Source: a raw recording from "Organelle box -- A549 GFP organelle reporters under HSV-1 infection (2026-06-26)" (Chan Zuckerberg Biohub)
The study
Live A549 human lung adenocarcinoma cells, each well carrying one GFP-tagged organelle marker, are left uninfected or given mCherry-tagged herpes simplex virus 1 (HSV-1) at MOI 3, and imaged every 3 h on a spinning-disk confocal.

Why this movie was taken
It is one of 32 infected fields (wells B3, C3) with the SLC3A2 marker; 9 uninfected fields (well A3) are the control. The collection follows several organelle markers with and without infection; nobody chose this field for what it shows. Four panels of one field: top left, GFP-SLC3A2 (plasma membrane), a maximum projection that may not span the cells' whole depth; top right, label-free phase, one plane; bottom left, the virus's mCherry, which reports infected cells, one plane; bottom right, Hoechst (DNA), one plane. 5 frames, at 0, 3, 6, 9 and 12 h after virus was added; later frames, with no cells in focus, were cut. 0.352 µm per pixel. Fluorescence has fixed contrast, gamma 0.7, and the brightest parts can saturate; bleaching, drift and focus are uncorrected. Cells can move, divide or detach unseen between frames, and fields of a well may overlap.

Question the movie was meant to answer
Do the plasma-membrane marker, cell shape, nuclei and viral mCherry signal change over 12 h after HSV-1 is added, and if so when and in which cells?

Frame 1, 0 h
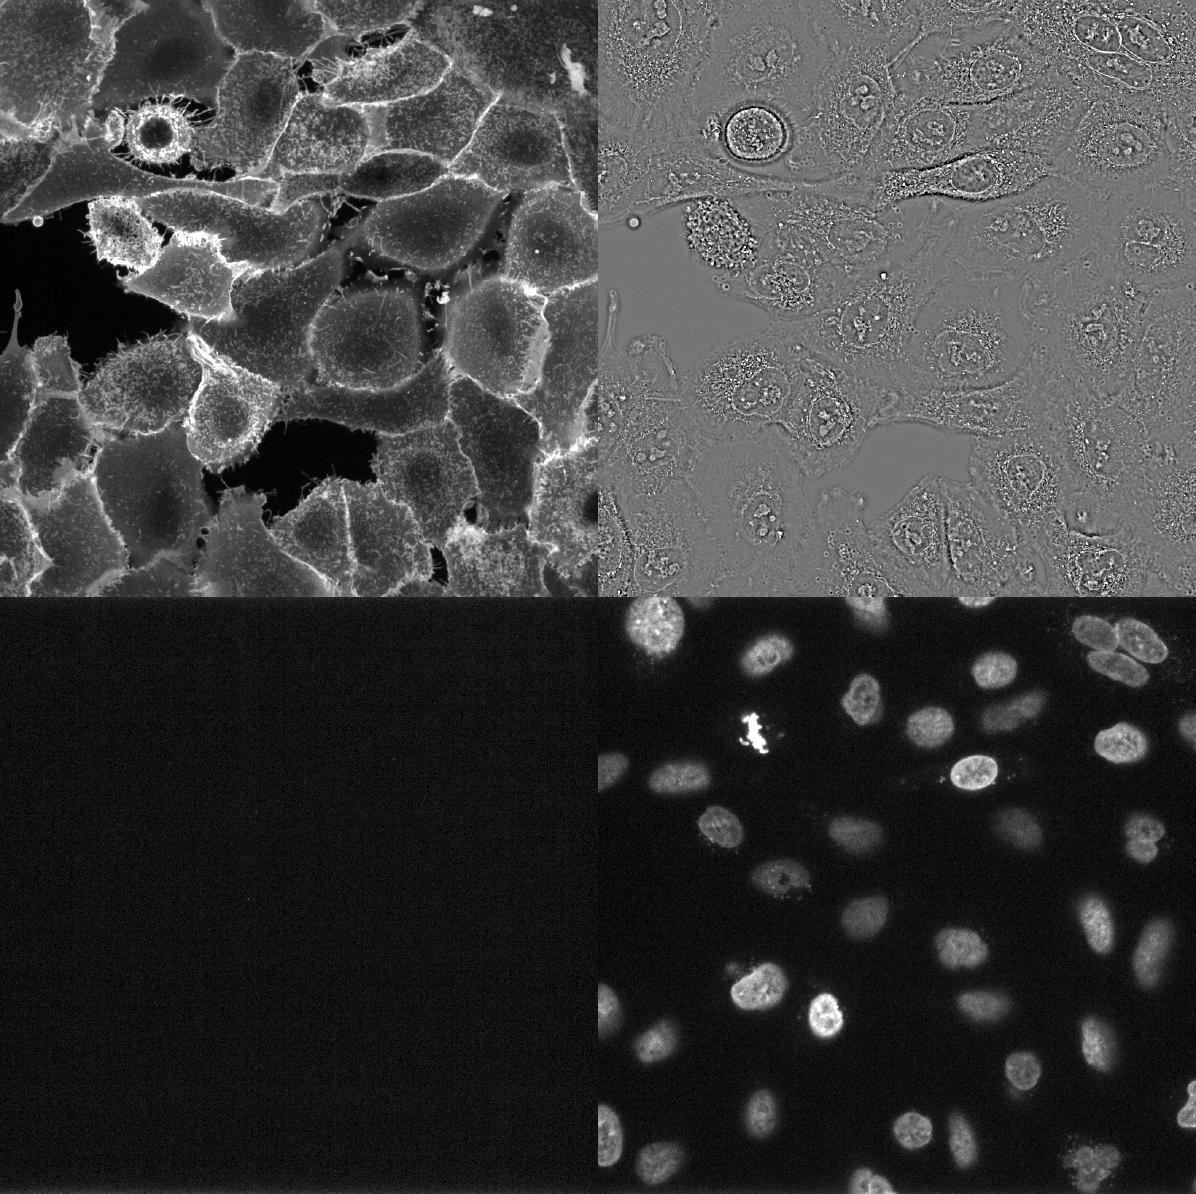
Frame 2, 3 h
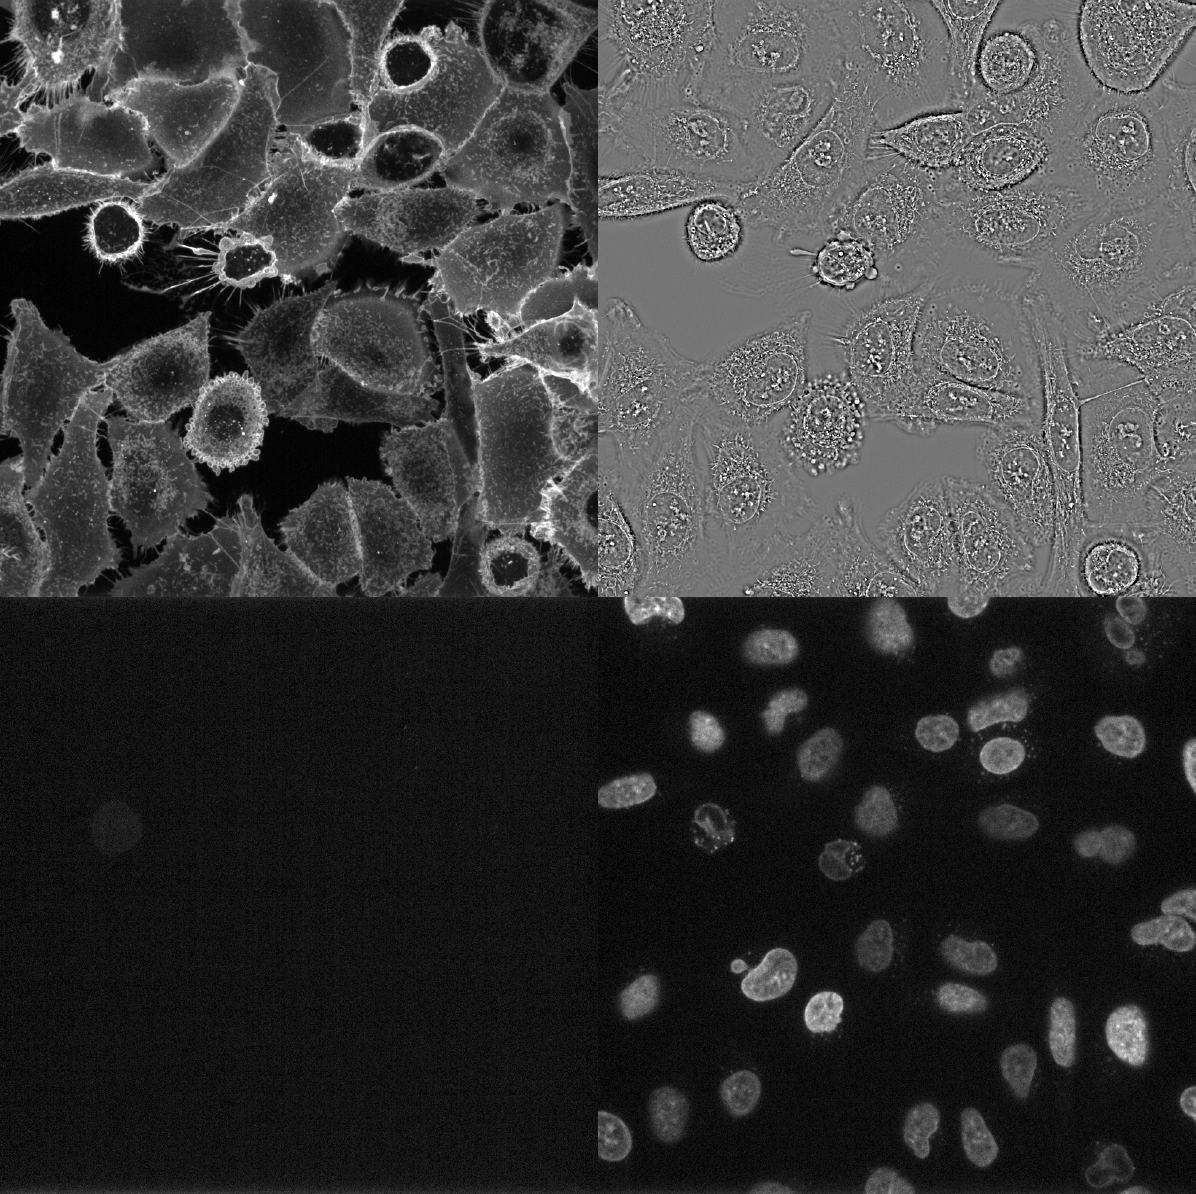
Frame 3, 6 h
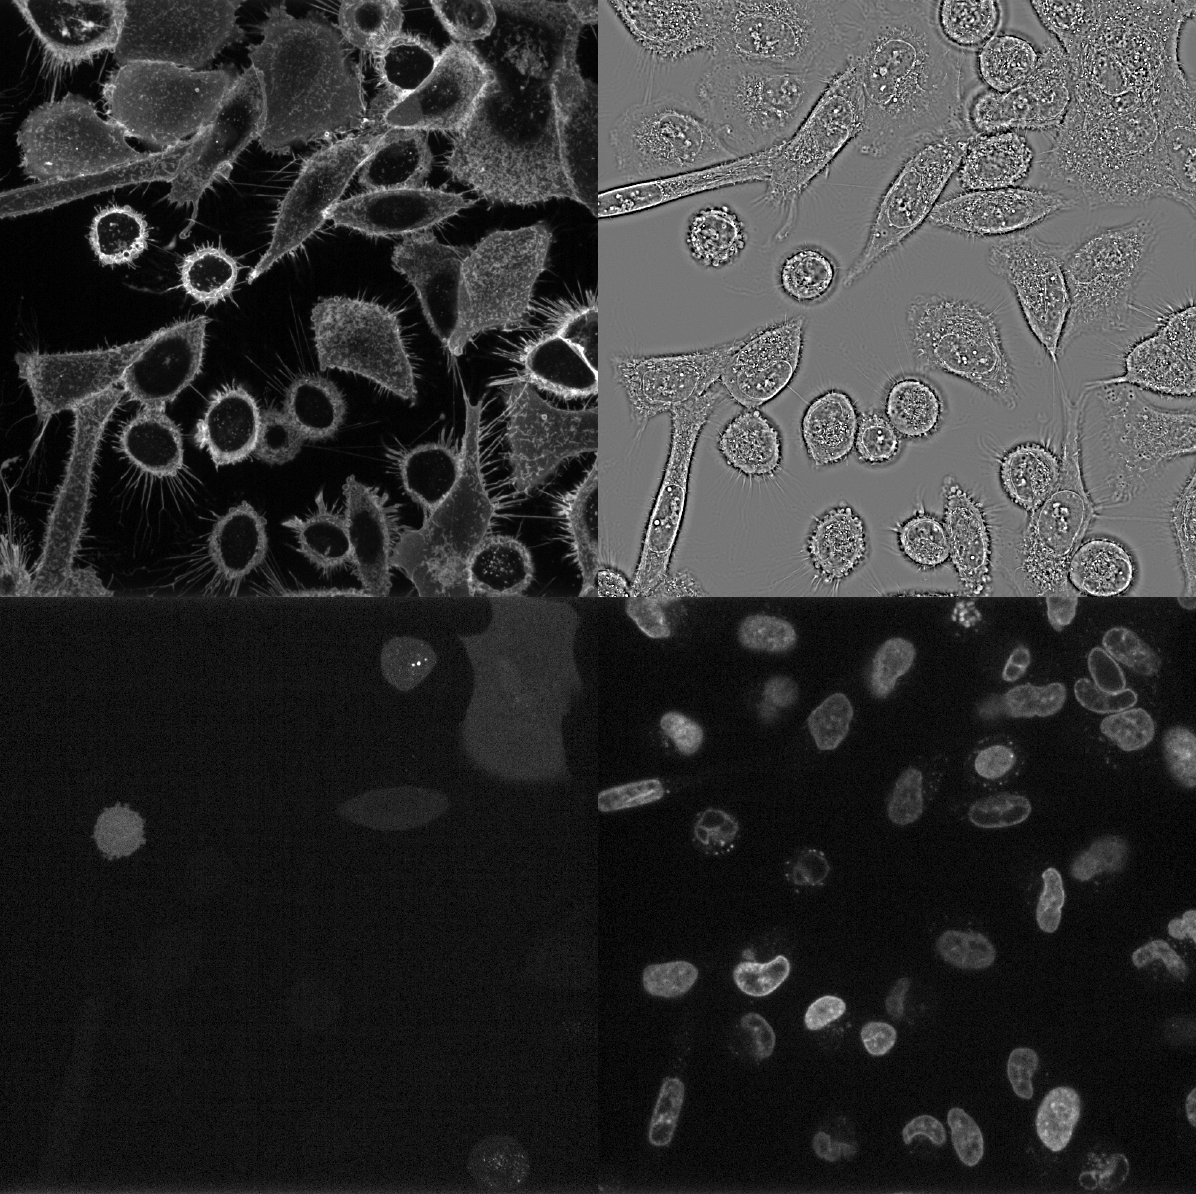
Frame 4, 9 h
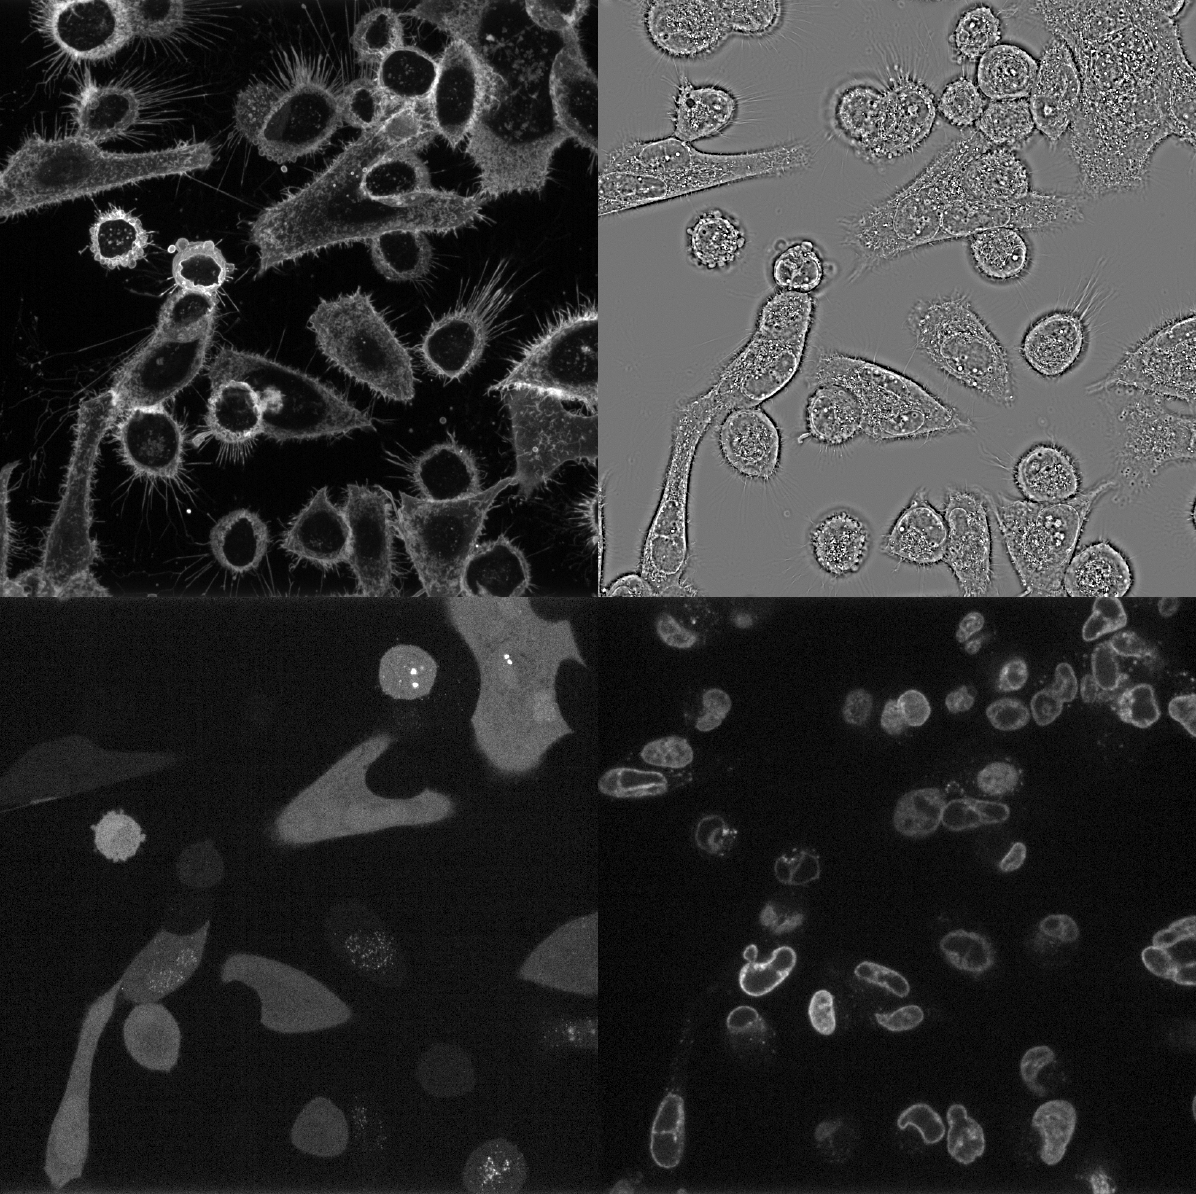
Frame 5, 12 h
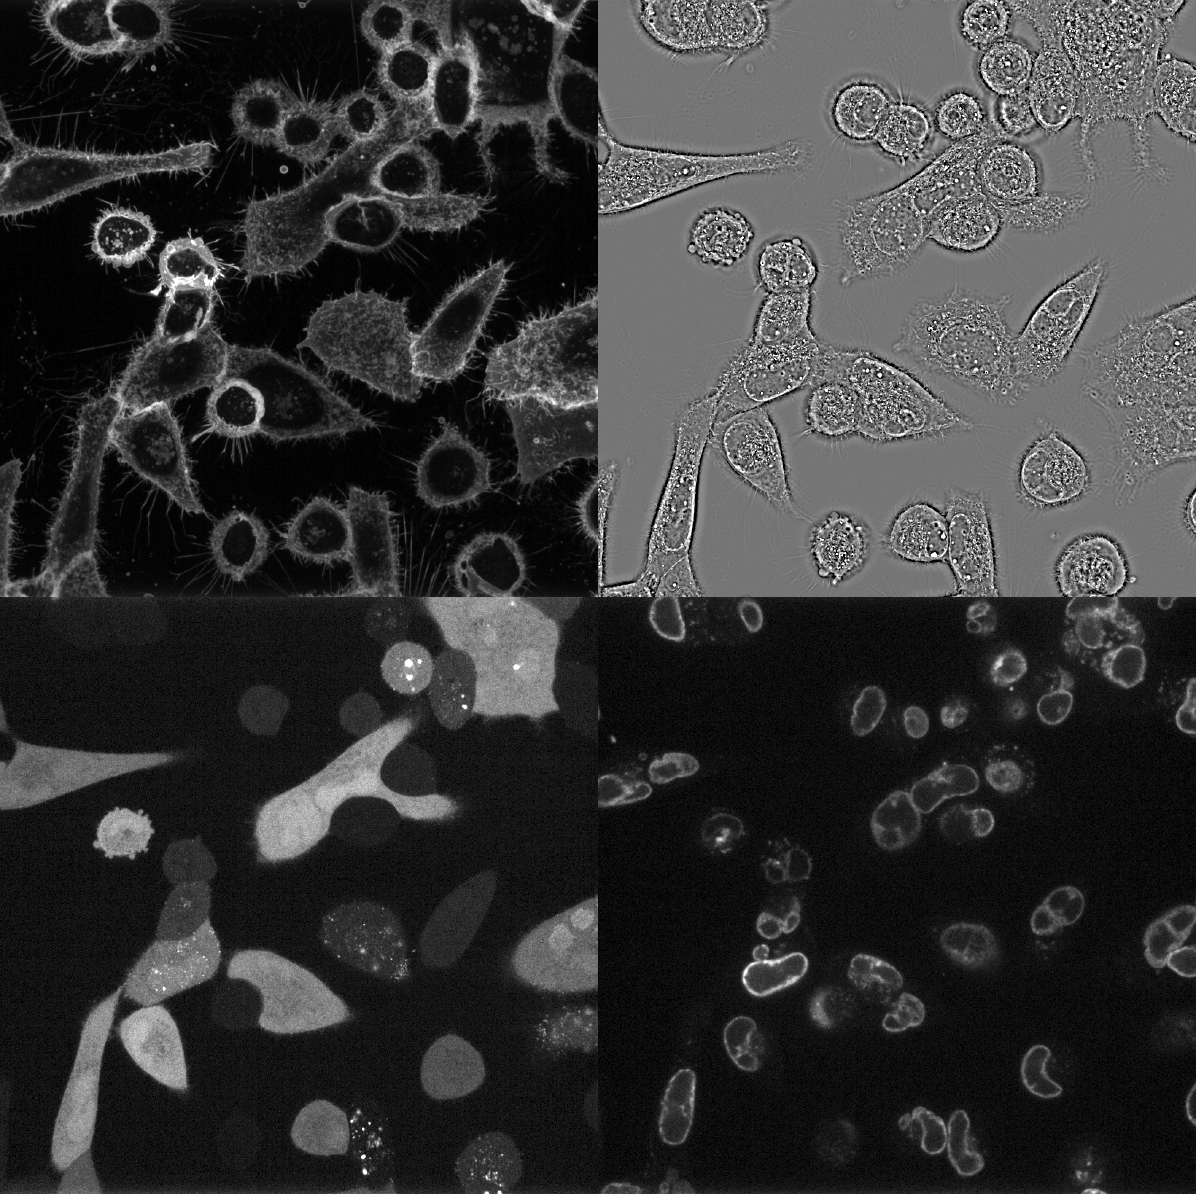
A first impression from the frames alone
Rounded infected cells respread along the axis of their retained retraction fibres. Seen: at 9 h the rounded cell beside the central flat cell carries a bundle of SLC3A2-positive fibres biased to one side. At 12 h a spindle cell lies there with its long axis along that bundle. The rounded cell in the lower left group, also fringed with fibres, becomes a teardrop whose tip points into the area its fibres occupied. Both are mCherry-positive at 12 h. Established: mitotic cells use retraction fibres as an adhesive memory for respreading. Inference: virus-associated rounding leaves adhesion anchors intact and contraction can relax during viral expression, so it is not simply terminal detachment. The earlier notes report respreading but not its alignment with the fibres.

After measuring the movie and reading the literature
Two infected round cells respread towards their fibres
Two herpes-infected cells that had rounded up stretched out again towards thin threads they had left stuck to the dish, but across 23 measured infected cells this happened no more often than the available free space predicts.

The test this claim needs came out against it as a rule. If infected cells use leftover retraction fibres as a memory, their extensions should point at the fibres more often than free space allows. In four infected movies 8 of 23 did, against 7.2 expected (p 0.31); in the three movies other than this one, 5 of 19 against 6.2. Earlier, cruder tests agreed: 8 of 46 and 4 of 16. The final measurement scores an uninfected mitotic cell at 0.2 degrees, so it can see a clear case, but 23 events cannot exclude a modest bias.

What stands is description, 2 of 2 named cells. At 9 h cell A is round with a dense bundle to the upper right; at 12 h it is a spindle filling that sector. Cell B, round with a downward fan at 6 and 9 h, becomes a teardrop whose tip lies in the fan but leaves an equally fibrous sector empty. With neighbouring cells excluded, sector matching beats 9 of 10 shifts for A and 11 of 11 for B; a whole-circle correlation did not support A (p 0.74) and was inconclusive for B (p 0.17). B had room only near its fan, so free space explains it nearly as well. Neither cell divides. B respreads while its viral mCherry rises from 74 to 155; A has no detectable mCherry when round and is dim at 12 h. So, at least for B, rounding was not terminal.

Other infected movies hold matching cells, such as one in B_3_0 at 2 degrees, and contrary ones: a spindle perpendicular to its fibres in B_3_0, and cells with dense fans in the main movie and B_3_10 that shrink, vanish or stay round. Of ten measurable cells that I picked by eye, four were within 19 degrees and six at 88-117.

In uninfected A_3_5 a rounded cell with fibres above and below is followed at 9 h by long cells in both directions, apparently mitotic respreading along fibres. The nearest paper opened, PMC7614879, states that behaviour for daughter cells; PMC5425256 shows reversible rounding in vaccinia infection. What is left as new is two HSV-1-infected cells.

Guidance by fibres, intact adhesion, relaxed contraction and any role of the virus are untested: there is no adhesion or force reporter, no cutting and only 3 h sampling. GFP is a maximum projection and cannot show that fibres touch the substrate, but single-plane phase shows the same shape changes.

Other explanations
1. Free space: neighbours block both fibres and spreading. For: population result equals the free-space expectation (8 of 23 vs 7.2); B touches a cell above and any direction in its free space already lies near its fan (mean cosine 0.78). Against: A's free space is wide (mean cosine 0.11) yet it fills the densest sector. About 40%.
2. Ordinary migration or repeated retraction and protrusion. For: cells move between frames; A had no detectable mCherry at 9 h. Not separable at 3 h. About 15%.
3. Post-mitotic respreading: no division seen in A or B. Under 5%.
4. Different cell in the same place: A about 7%, B under 3%.
5. Processing: GFP is a maximum projection, so fibres and body at different heights can be superposed and fibre contact with the substrate is not shown. Phase, a single plane, shows both shape changes and A's fibres, so projection did not create the shapes. Contrast is fixed, drift about 2 px. The 3 h sampling and hand-picked cells could create an apparent rule. Under 3% for the shapes.

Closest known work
Nearest, opened (passages): PMC7614879, which states that daughter cells respread along retraction fibres into the mother's footprint. Same: geometry. Differs: mitosis, no virus.
PMC5425256 (opened, passages): vaccinia contracts HeLa cells, which respread after about 3 h 40 min. Same: reversible rounding in infection. Differs: other virus; no direction relative to fibres in the passages read.
PMC10165398 (opened, passages): Accutase-rounded interphase cells leave fibres whose tips slip, unlike mitosis. Differs: no virus.
PMC6249643 (opened, passages): vaccinia shrinkage and recovery, cites later flattening; HSV-1 imaged, no fibre-aligned respreading in the passages read.
PMC5086611 (not opened, abstract opening): alphaherpesvirus US3 and actin, a lead only.
Left as new: two HSV-1-infected A549 cells that respread towards their fibres; not a rule or mechanism.

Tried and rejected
Isolated-component pairing caught few respreading cells. Watershed tracking: 16 spreading infected cells with biased fibres, 4 within 45 deg, 4 beyond 135, V 0.03, p 0.43; median axis angle 44 deg (chance 45); 9 elongated cells, V 0.35, p 0.07, but their median axis angle 61 deg; B lost. A check failed (NaN). Ray test: 80 cells, correlation 0.04 vs 0.01 rotated, p 0.32; 46 extensions, 8 within 45 deg, 14 beyond 135, V -0.06, p 0.72; touching cells merge. B's 6-9 h entry there (136 deg) is such a merge. Its hand-picked list, chosen after seeing both frames: 4 of 10 measurable cells within 19 deg, 6 of 10 at 88-117 deg; I judged some of those six aligned by eye, which the numbers do not support. One listed cell (C_3_4 240,250) had no visible bundle and could not be measured, yet it elongated. Improved test with own-cell masks and a free-space null: 8 of 23 vs 7.2 expected; 5 of 23 beyond 135 deg; mean fibre percentile at the extension 0.62. Population pixel test: new body often on fibre-rich pixels (main 9-12 h, 16-24 px, 0.236 vs 0.121), but some intervals equal or reversed (C_3_4 6-9 h, 0.057 vs 0.082; B_3_10 15-18 h, 0.075 vs 0.088); uninfected A_3_5 9-18 h mostly reversed, A_3_0 mixed. Pixels are clustered, so not used as proof.

